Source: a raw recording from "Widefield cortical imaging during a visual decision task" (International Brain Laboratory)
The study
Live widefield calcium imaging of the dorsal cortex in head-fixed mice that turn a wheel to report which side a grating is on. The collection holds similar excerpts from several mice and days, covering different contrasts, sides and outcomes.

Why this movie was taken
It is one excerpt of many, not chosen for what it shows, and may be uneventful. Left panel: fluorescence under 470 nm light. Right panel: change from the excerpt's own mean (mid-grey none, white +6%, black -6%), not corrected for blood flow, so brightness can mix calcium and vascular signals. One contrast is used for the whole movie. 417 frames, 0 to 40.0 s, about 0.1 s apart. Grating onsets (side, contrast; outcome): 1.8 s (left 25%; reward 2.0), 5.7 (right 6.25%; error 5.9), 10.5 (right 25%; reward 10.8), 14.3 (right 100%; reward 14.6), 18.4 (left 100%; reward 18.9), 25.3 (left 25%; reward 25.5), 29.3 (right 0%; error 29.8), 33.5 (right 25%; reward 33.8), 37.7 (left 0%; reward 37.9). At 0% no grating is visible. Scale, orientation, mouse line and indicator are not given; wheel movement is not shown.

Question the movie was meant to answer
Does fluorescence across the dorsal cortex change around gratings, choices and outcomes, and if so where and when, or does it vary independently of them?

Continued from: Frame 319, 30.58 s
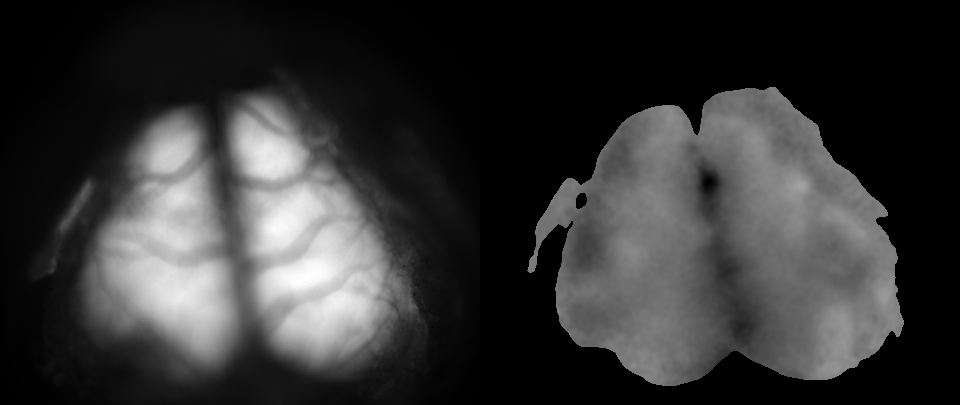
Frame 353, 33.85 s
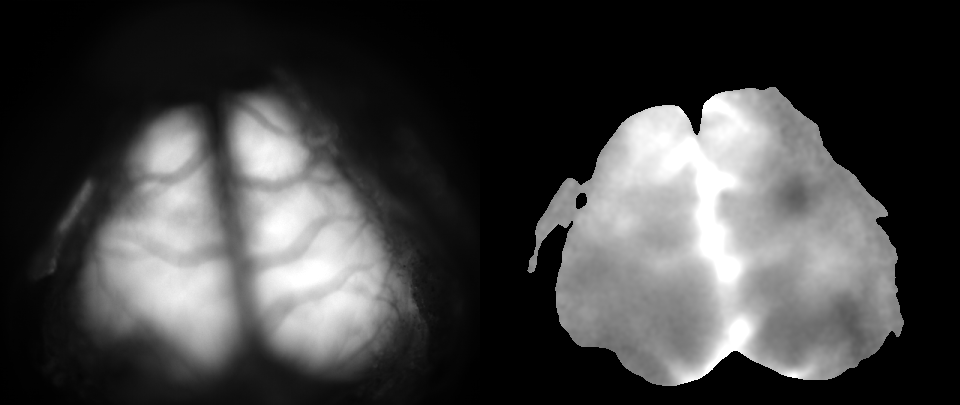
Frontal cortex stays active on both sides through the wait after the error: paired patches remain bright from 31.15 to 33.27 s. Their level steps with the sinus, about +3% when the vein is bright and +1% when it is dark, so a vascular or movement signal adds to them. They nevertheless stay above average when the vein is darkest, which favours some sustained neural activity, perhaps movement or preparation. Lateral posterior cortex also brightens on both sides at 31.15 s, without a grating, and partly returns at 33.27 s.

Posterior cortex then dims in paired patches at 32.79 s, while the sinus is above average, and by 33.27 s the darkness, now strong, sits at the back edge around the midline. This medial shift resembles that near 13.7 s and restores some support for a travelling fall in activity.

At 33.75 s, just before reward, frontal cortex on both sides leads the next widespread rise. By 33.85 s the sinus and back edge are very bright, so venous or movement signals dominate there. Neither visual area shows a clear response to the right grating. A focal lateral patch in the better-exposed hemisphere, bright at 32.21 s, is now dark, from delayed blood inflow or reduced firing.

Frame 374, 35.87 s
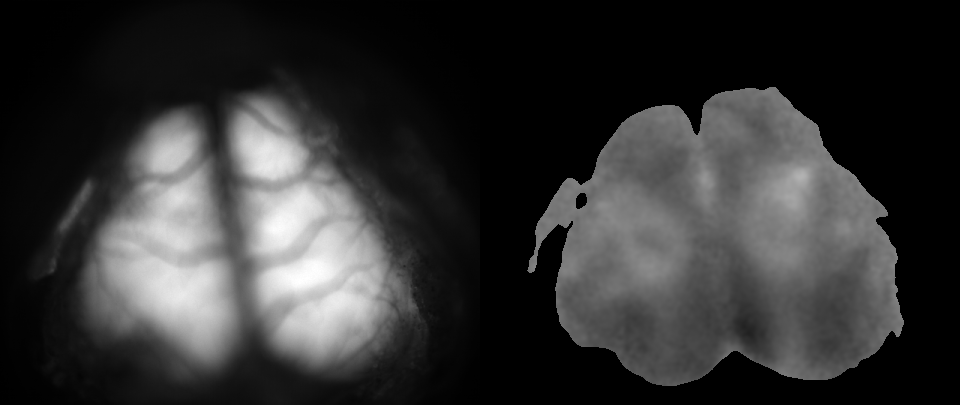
Lateral sensorimotor cortex of the less-exposed hemisphere fires a strong focal burst just after reward. It reaches +6% at 34.13-34.33 s, is weaker by 34.52 s and has largely gone by 34.81 s, with only a faint counterpart opposite. Such a one-sided focus away from the sinus fits local calcium entry, perhaps from limb or orofacial movement. The same spot is slightly dark at 35.19 s, about when blood inflow would be expected.

Posterior medial cortex, probably retrosplenial with adjoining visual areas, dips in paired patches at 34.23 s while the sinus is still bright, then recovers within 0.3 s, so reduced firing is likelier than venous filling. It goes on to brighten from about 34.6 s and peaks on both sides at 35.10 s near +4%, while the sinus fades towards average, so this is probably another synchronous burst. It began before the grating's expected offset near 34.8 s, so disappearance of the grating did not start it, although it could have added to the peak. The lateral back patch of the better-exposed hemisphere also brightens modestly from 34.52 s, here after a right grating.

The posterior rise drops away by 35.29 s, and posterior cortex is dim on both sides by 35.58 s, probably from less firing plus blood inflow, while paired middle patches stay relatively bright, as at 20.19 s.

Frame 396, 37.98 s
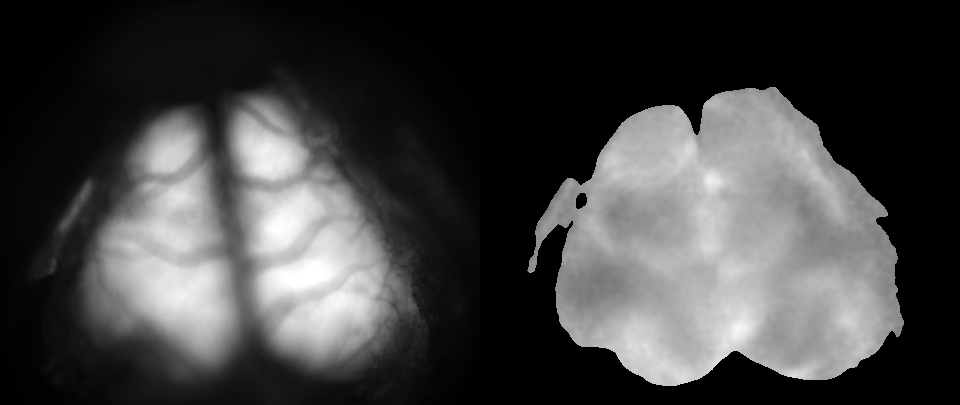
Retrosplenial cortex, or what is probably it, briefly falls quiet on both sides. The posterior midline tissue darkens together with the sinus at 36.44 s. One frame later the frontal sinus has flipped to bright, yet two dark lobes still flank the posterior midline at about -4%, with a lighter strip between them. They are absent at 36.25 s, fade by half at 36.63 s and are gone by 36.73 s, too brief for ordinary blood inflow. Because the onset coincides with the sinus darkening, a vascular or movement signal may share in it, but the lobes' persistence through the flip favours a synchronous drop in firing. This dip supports a neural contribution to the earlier midline dimming.

Visual cortex then brightens on both sides, first in the less-exposed hemisphere at 37.21 s and in both by 37.60 s, just before onset, while paired middle, probably sensorimotor, patches are dark. This repeats the opposition seen at 25.19 s, again without a grating. The dark midline wedge now reaching the back edge is less certain, because the sinus is dark too.

By 37.98 s, 0.3 s after a trial start with no visible grating and just after reward, nearly all cortex and the sinus are bright. As at 29.81 s, wheel movement or arousal fits better than visual drive, with vascular or motion signals mixed in.

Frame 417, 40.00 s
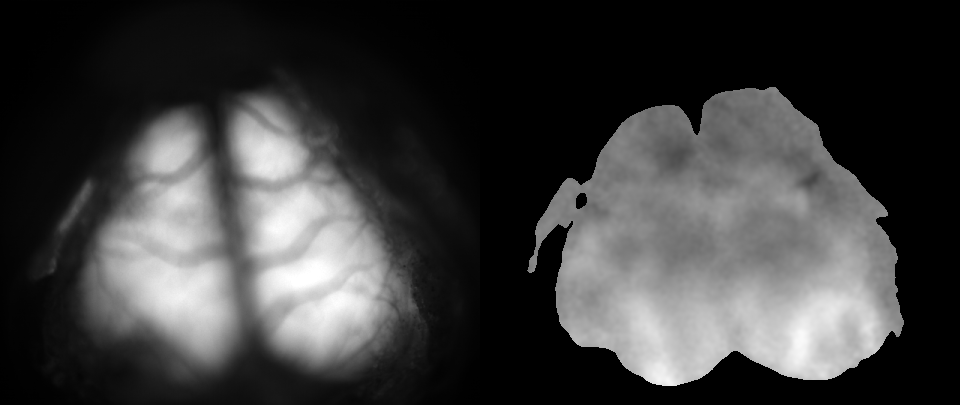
The cortex leaves the choice with local bursts that no grating can explain, since none was visible. The widespread rise declines but does not end: the cortex stays about 1-2% above average to the end of the excerpt, perhaps with continued licking or movement. The sinus flashes along its full length at 38.65 s, again vascular or movement-related. A frontal-lateral, probably sensorimotor patch in the better-exposed hemisphere brightens from about 38.5 s, stays high from 38.85 to 39.33 s and has faded by 40.00 s, with a broader, fainter counterpart opposite. This fits local calcium entry, perhaps from licking or limb movement. Paired medial frontal patches stay dark meanwhile.

Faint dark lobes flank the posterior midline at 39.33 s, for about 0.1 s, resembling the probable retrosplenial dip at 36.54 s but weaker. Lateral visual cortex of the better-exposed hemisphere then climbs to nearly +6% at 39.81 s, and by 40.00 s the back of both hemispheres is bright. The patch lies where the candidate response near 19 s was and is about as strong, yet no grating was shown, so that response cannot be credited to the left grating. The lag of nearly 2 s after reward is similar to the first trial's burst, so disappearance of a visible grating is not needed for such activity. Across the excerpt, choices accompany widespread rises, but no one-sided visual response is established.

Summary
Neurons of the mouse dorsal cortex should brighten the indicator as calcium enters during firing, while haemoglobin and brain movement also alter this uncorrected signal. Both hemispheres mostly rise and fall together. Nearly the whole cortex brightens around each choice, whether rewarded (2.12, 10.96, 14.71, 18.65, 37.98 s) or wrong (5.96, 29.81 s), fitting wheel turning or arousal, but the sagittal sinus flips at the same moments, so vascular or movement signals are mixed in.

Between choices, regional activity continues. Posterior medial cortex, probably retrosplenial with adjoining visual areas, bursts on both sides at 7.88, 11.83, 12.40, 17.60 and 35.10 s and dips at 12.12, 21.44 and 36.54 s. Paired middle, probably sensorimotor, cortex can be dark when posterior cortex is bright (7.98, 17.60, 25.19 s). Lateral patches fire brief local bursts, on both sides at 8.17 s and mainly on one at 23.37 and 34.23 s. Some brightenings are followed by local darkening about a second later (20.19, 26.44 s), consistent with delayed blood inflow, though reduced firing could contribute.

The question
The movie answers partly. Fluorescence changes around choices: a widespread rise accompanies all nine, present even away from the midline, though at 33.85 s the sinus and back edge dominate. It starts before feedback at 18.56 and 29.62 s, the latter without a visible grating, so neither reward nor visual drive is required. A rise near trial onset also appears in other excerpts from this mouse and in another mouse, and in a comparable wheel task activity spreads over both hemispheres before movement (PMC8324299). Blood-related signals can add to it, since even an activity-independent fluorophore appears to brighten by about 1% at locomotion onset in visual cortex (PMC12119086).

No one-sided visual response is established: the full-contrast right grating gives none at 14.52 s, and the candidate at 18.65-19.42 s was preceded by brightening of the same patch before the grating. That patch is about as bright at 8.65 s, long after a choice, and at 39.81 s, with no visible grating. No consistent outcome signal separates the two errors from rewards. Large changes also arise independently of marked events (7.88, 17.60, 22.40 s). Missing wheel data and blood correction prevent assigning causes.

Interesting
First, probable retrosplenial cortex switches between bright and dark on both sides within a second, sometimes while the sinus does something else (12.12, 21.44-22.02, 36.54 s) and sometimes opposite to middle cortex (7.98, 17.60 s). This could be competition between internal and sensorimotor network states. I am moderately confident it is partly neural; blood-corrected imaging over many trials, with pupil and facial video, would test this.

Second, the sinus and tributary veins can change within 0.1 s (18.56 s), and at 22.40 s all of them darken together. Sideways shifts of the brain are too small to explain this, so venous filling or movement along the optical axis, perhaps with body movement, is likelier. I am fairly confident this is not mainly calcium; a 405 nm channel and wheel traces could separate the causes.

Third, a one-sided lateral burst at 34.23 s follows reward and has only a faint counterpart. It may report a limb or orofacial movement. Local firing is likely, the movement uncertain; atlas alignment with paw and lick tracking would test it.

